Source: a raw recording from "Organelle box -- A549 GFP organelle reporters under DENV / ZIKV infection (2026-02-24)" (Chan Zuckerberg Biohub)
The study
Live A549 human lung adenocarcinoma cells, each well carrying one GFP-tagged organelle marker, are imaged every 6 h with dengue virus, with Zika virus, or uninfected (two replicate wells).

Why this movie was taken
It is one of 9 dengue fields from well C2 with this marker; 9 Zika and 17 uninfected fields allow comparison. It was not chosen for what it shows and may be uneventful. Left panel: GFP-tagged TOMM70, marking the mitochondrial outer membrane, spinning-disk confocal maximum projection that may not span the full cell depth. Right panel: label-free phase of the same field, one plane, reconstructed from brightfield. Scale 0.352 µm per pixel. Four frames, at 0, 6, 12 and 18 h after the first; filming began a few hours after virus was added, exact delay and dose not given. No channel reports which cells are infected. Cells can move, divide or detach unseen between frames. GFP is reduced in size and shown with fixed contrast and gamma 0.7; the brightest parts can saturate. Bleaching, drift and focus are uncorrected. Fields of one well may overlap and are not independent replicates.

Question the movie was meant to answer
Do the mitochondrial marker's distribution and brightness, or the cells' shape and number, change over 18 h in the dengue-exposed well, and if so how?

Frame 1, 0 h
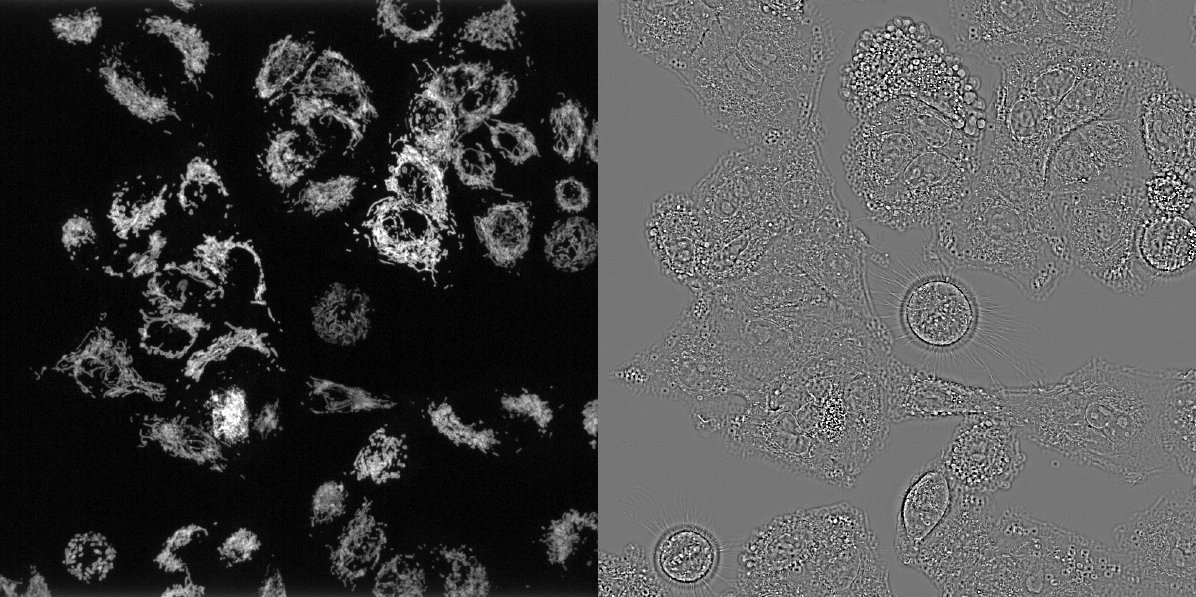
The mitochondria of these A549 lung carcinoma cells form networks that fusion and fission continually remodel and that move along microtubules. TOMM70, an outer-membrane receptor that passes precursor proteins to the TOM import channel, also helps MAVS relay RNA-sensing signals in other work (PMC7583919). Dengue replicates on ER membranes, and published studies report opposite mitochondrial outcomes: elongation of the network (cited in PMC7920353), and impaired fusion through mitofusin cleavage, shown in A549 cells (PMC4696832). The series asks whether either appears here, or whether cells round up or die.

A few hours after virus addition, most cells are spread in cohesive islands, with TOMM70 marking threads and short rods around dark nuclei, often massed on one side. Tagged-protein level differs widely between neighbours, so brightness alone cannot identify infection. Two isolated round cells keep radiating retraction fibres: one holds short filaments throughout, the other separate round mitochondria. Each has a bar of bright granules across its middle, probably chromosomes on a metaphase plate seen edge-on, so both are probably in mitosis rather than detaching. In one island, two neighbouring cells are studded with large blebs or vesicles, yet TOMM70 fills both with intact networks, so they look alive; debris from an unlabelled cell lying on them is the alternative. With such variation already present, and no infection marker, this is a mixed baseline rather than evidence of a dengue effect.

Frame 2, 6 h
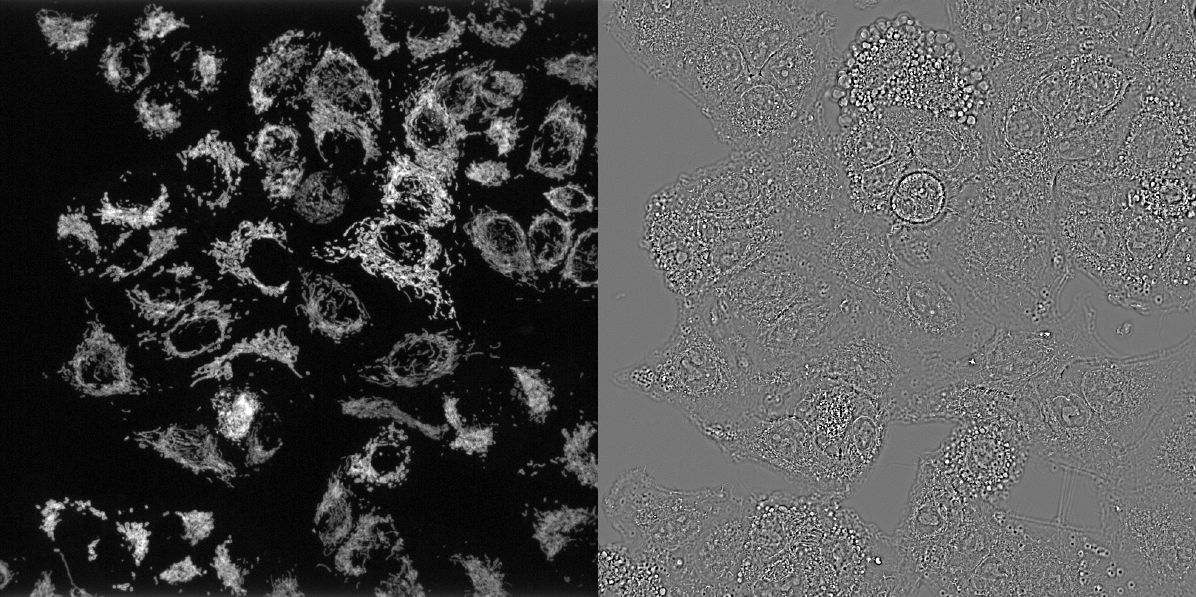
The cells are still spreading and probably proliferating, with no field-wide mitochondrial response to dengue. Both isolated round cells are gone from their places, where flat cells now stand. Two moderately labelled cells with long, threadlike networks lie in and beside the central gap, plausibly daughters of the first round cell, and several small cells with short mitochondria occupy the second site. This supports mitotic rounding, although divisions and migration went unseen. A new round cell filled with filaments, near the blebbed pair, shows no clear chromosome bar and could be entering mitosis or have moved in.

The islands have merged across much of the open space, with cell-free area falling from about 22% to 12% of the field, and the brightest cells extend mitochondria outward as they spread, probably along microtubules. Threads, rods and one-sided masses still coexist, so neither general elongation nor fragmentation is evident. The two bleb-studded cells keep their networks and have spread wider beneath the blebs, which argues against both being in apoptosis. Any infection is either early, sparse or not altering this marker visibly.

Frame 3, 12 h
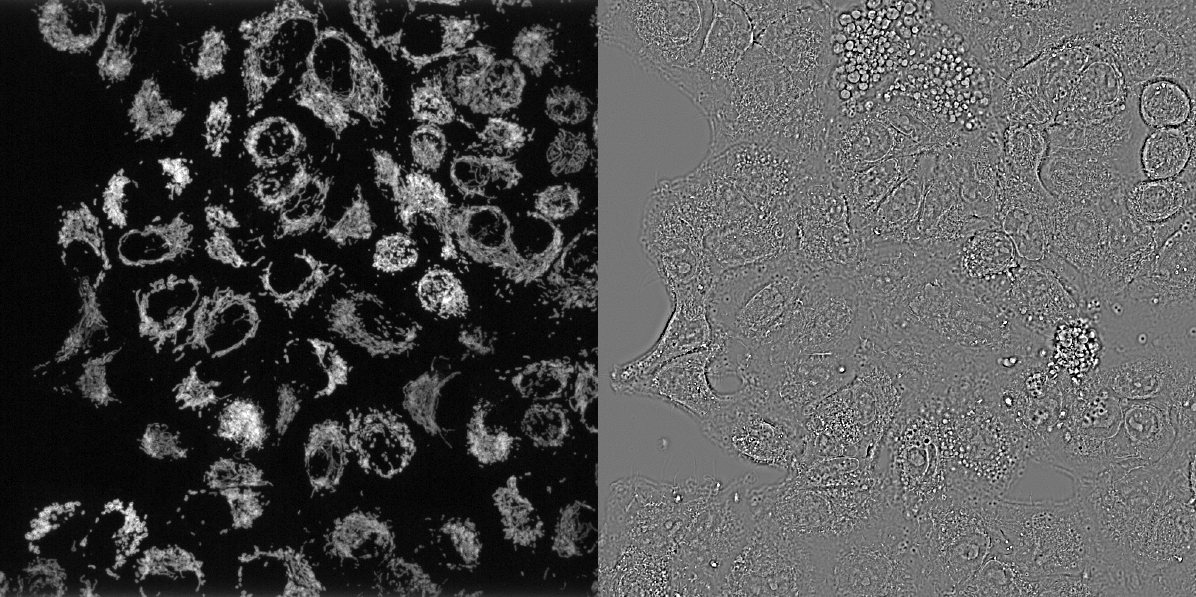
The population keeps growing and closing its gaps, with about 8% of the field still cell-free, while one cell probably dies, still without a field-wide mitochondrial response to dengue. The round cell below the blebbed pair is gone and narrow, spread cells occupy its area, so mitosis is the likelier of the earlier readings. Where the brightest cell stretched long threads, two similarly bright, compact cells now hold short mitochondria, plausibly its daughters after mitotic fission, though contraction is possible. Three rounded cells in a row at the right edge may also be dividing.

The blebs over the pair have become rounder and more separate, in two clusters that each cover one of the two cells. Both cells have spread further and keep networks around large nuclei, so the vesicles do not show that either is dying; whether they are still attached blebs or shed vesicles cannot be told. A second, smaller cell nearby is different: it is contracted into a ball of blebs with scattered debris, and only a small, dim clump of TOMM70 remains inside its outline. Apoptosis is plausible, but infection is untested. One cell keeps short, beaded mitochondria while spreading wider. Its fragmentation predates this interval and sits beside threadlike neighbours, so it cannot be assigned to the virus.

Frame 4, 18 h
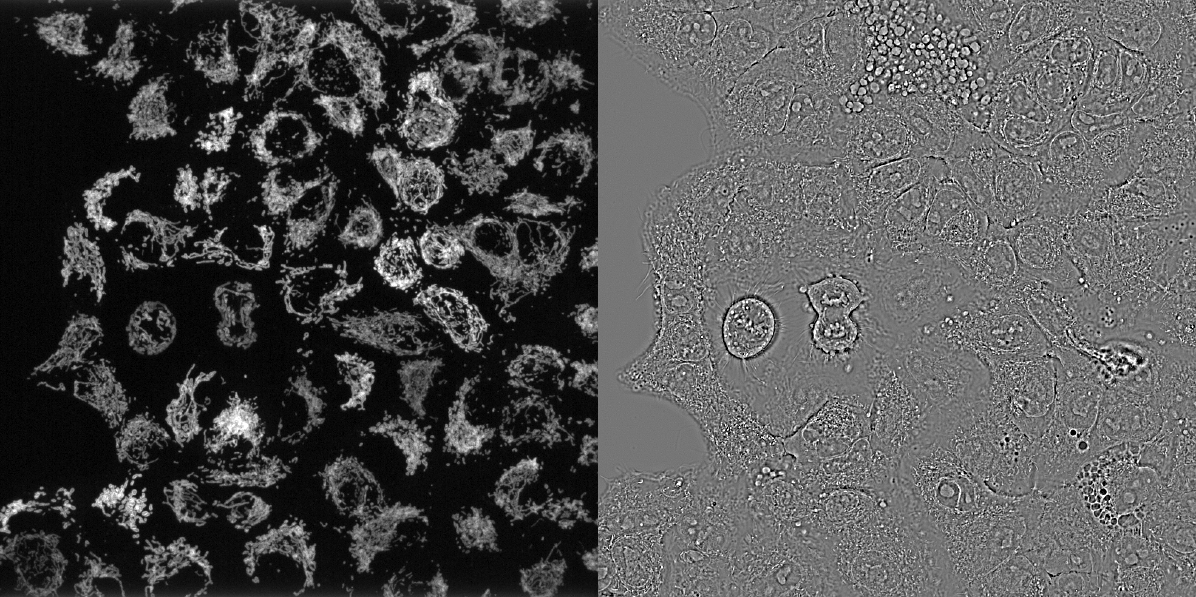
The population is still dividing, and at this last time point there is no field-wide mitochondrial response to dengue. Where two flat neighbours ringed their nuclei with mitochondria at 12 h, one cell, probably one of them, is now in cytokinesis. Its furrow pinches the body and a chromosome mass sits in each half, while TOMM70-marked rods and short threads line both halves, so each daughter inherits mitochondria. The other is round, with a granular bar across it and mitochondria largely excluded from that region, probably in metaphase. The three rounded cells at the right edge have given way to flat cells, which favours mitosis. Where the lower of the two bright compact cells lay at 12 h, a similarly bright cell is now spread with long threads, consistent with refusion after division; two other bright cells beside it are still compact.

Near the second blebbing cell's earlier place lies a dense, dark remnant, probably the same cell after death. The two bleb-studded cells still carry their vesicles and intact networks 18 h on, so both have so far survived. One cell near the edge of the field now carries large vacuoles but keeps its mitochondria, and bright cells around the former site of the fragmented round cell still hold short, clumped mitochondria, much as at 12 h. Stress is possible, but infection is untested. Threads, rods and clusters still coexist across neighbours, much as in uninfected wells.

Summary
A549 cells spread, divide and pass on mitochondria whose shape reflects fusion, fission and microtubule transport. TOMM70, an import receptor, marks their outer membrane. At 0 h the cells formed separate islands, with labelling already differing widely between neighbours and threads, rods and beads coexisting. Two isolated round cells, each with a probable metaphase plate, were replaced by flat cells by 6 h, when spread cells occupied the central gap. Later frames kept this pattern: rounded cells present at one time point were replaced by spread ones, and at 18 h one cell was in cytokinesis with mitochondria in both halves beside another round, probably metaphase cell. Cell-free area fell from about 22% to 7% of the field. Division probably explains much of the crowding, although migration contributed unseen. Death was rare: one cell, a ball of blebs with little TOMM70 at 12 h, was probably the dense remnant seen at 18 h. Two neighbours studded with blebs or vesicles from the start kept intact networks and spread throughout, so they were probably alive.

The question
The movie answers partly. Cells become more crowded and, judging by the divisions, more numerous from 0 to 18 h and mostly stay spread, with scattered rounding and one probable death. Mitochondria keep their mixed shapes in all four frames, with no field-wide elongation, fragmentation or perinuclear collapse. Mean brightness within labelled areas falls by about 9%, and by 12% in a second dengue field, against 2 to 7% in three uninfected fields. With single wells, bleaching, saturation and uneven expression, so small a difference cannot be assigned to dengue. The three uninfected fields show the same gap closure, rounding, divisions and mix of mitochondrial shapes, so nothing here stands out as a dengue effect. The movie cannot exclude one: infected cells are unmarked and the dose and exact delay are unknown. In A549 cells, impaired mitochondrial fusion was shown 24 h after a high dose (PMC4696832).

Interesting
1. Fragmented mitochondria may persist through division. The isolated round cell with separate round mitochondria at 0 h was followed, in the same place, by small cells with short ones at 6 h, and bright cells nearby held short or globular ones at 12 h and short, clumped ones at 18 h. High TOMM70 expression or lasting stress could cause this. Confidence is low because lineage is unseen. Test with frequent imaging, a membrane-potential dye and comparison with untagged cells.

2. Two living cells carry large blebs or vesicles for 18 h while their mitochondria stay networked. Non-apoptotic blebbing from a weakly attached cortex, or debris from an unlabelled dead cell, could explain this. Dengue is not required: uninfected cells also show smaller bead-covered surfaces over normal mitochondria, and a similarly blebbed pair in a Zika field was flat by 6 h. Survival over these frames is fairly clear, the cause unknown. Test with fast imaging, a membrane label, annexin V and a membrane-integrity dye.

3. One cell near the edge of the field has large vacuoles at 18 h but retains mitochondrial networks. Swollen ER, endosomes or macropinosomes are possible; ER-derived vacuolation is reported for Zika (PMC6971992). The vacuoles are clear, a viral link speculative. Test with ER and endosome markers plus staining for dengue antigen or double-stranded RNA.

